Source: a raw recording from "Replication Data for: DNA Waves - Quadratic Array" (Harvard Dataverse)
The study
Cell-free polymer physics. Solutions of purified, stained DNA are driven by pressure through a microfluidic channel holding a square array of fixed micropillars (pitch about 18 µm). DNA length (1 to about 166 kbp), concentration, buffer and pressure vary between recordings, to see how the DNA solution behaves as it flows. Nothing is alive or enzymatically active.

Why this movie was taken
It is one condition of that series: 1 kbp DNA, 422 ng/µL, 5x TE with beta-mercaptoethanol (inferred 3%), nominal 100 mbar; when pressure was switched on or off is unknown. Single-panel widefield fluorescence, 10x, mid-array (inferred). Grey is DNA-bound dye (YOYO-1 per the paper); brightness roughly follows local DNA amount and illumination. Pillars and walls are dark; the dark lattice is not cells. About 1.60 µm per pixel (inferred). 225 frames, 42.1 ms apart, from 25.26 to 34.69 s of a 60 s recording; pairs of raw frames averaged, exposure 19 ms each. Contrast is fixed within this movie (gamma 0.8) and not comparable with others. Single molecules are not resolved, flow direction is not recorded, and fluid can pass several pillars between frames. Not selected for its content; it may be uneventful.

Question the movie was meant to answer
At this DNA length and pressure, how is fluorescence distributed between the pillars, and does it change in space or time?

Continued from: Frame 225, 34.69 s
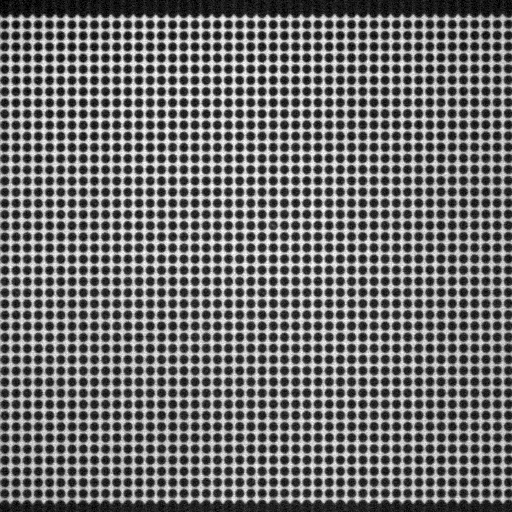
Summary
The system is purified, dye-stained 1 kbp DNA in buffer among fixed pillars, with nothing alive or enzymatically active. Each duplex should form a coil of roughly 0.12 µm, far smaller than the gaps of about 4 µm. At 422 ng/µL, neighbouring coils are probably just below overlap, so they brush against each other but hardly entangle. They should recoil in under a millisecond, so they can store little elastic stress, and mutual repulsion should resist bunching.

The solution is flowing. From about 25.5 to 25.9 s a faint speck crosses the whole field along one lane between pillar rows, at nearly 2 mm/s, and a second, fainter one possibly follows at 26.5 to 27.0 s. Meanwhile the DNA stays evenly spread from wall to wall: YOYO-1 brightness drifts by less than 0.1% over 9.4 s, and no depleted wake, travelling patch or growing deposit appears. The likely reading is short DNA acting as a passive passenger: fluid passes a pillar about every 9 ms, longer than a coil needs to recoil. The shape of individual coils was not measured.

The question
The movie answers the question clearly, within its noise and resolution. DNA fluorescence fills the spaces between pillars nearly uniformly, with no resolvable pattern in time; a coherent travelling wave of a few tenths of a percent should have been detectable. The frames at 25.26, 28.96, 30.61, 32.54 and 34.69 s show the same distribution. Broad shading stays fixed and matches the 50 mbar recording, so it is probably illumination. Relative to that recording, however, steady lanes parallel to the walls differ by about 1%, up to 2% beside one wall. They extend unchanged along the channel, so they are probably slight DNA concentration differences carried by the flow.

In the 1000 and 2000 mbar recordings of the same DNA, such lanes vary by more than 10%, so the evenness here belongs to low pressure. In related arrays, stripes along the flow were attributed to sample concentration differences and inlet focusing (PMC10893274). Thin wall layers, differences through depth, coil stretching and times outside this segment remain untested, and flow after about 27 s is inferred.

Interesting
First, the specks. Compared with similar specks in the 50 and 200 mbar recordings (roughly 1 and 4 mm/s), speed rises about in proportion to pressure, as for a simple viscous fluid. Confidence in the first speck is high, in the second low, and what they are is unknown. Sparse tracer beads would map the flow through each pore and confirm that it is steady.

Second, the faint lanes. They could come from incomplete mixing, from focusing at the inlet, or from DNA drifting across the flow. Confidence that they exist is good; their cause is open. Imaging the inlet and the array in turn, with a small inert dye mixed in, would separate DNA redistribution from uneven loading.

Third, the less-dark pillar. The same streak lies within it from start to end, and in the 50, 1000 and 2000 mbar recordings too, so it is probably a fabrication defect rather than DNA caught in this run. A dye-free or DNase rinse would test that.

Fourth, no bright rims grow although flow keeps bringing fresh DNA, so short DNA probably does not accumulate on these surfaces. A thin or already saturated layer would be missed; confocal imaging from first filling would test it.

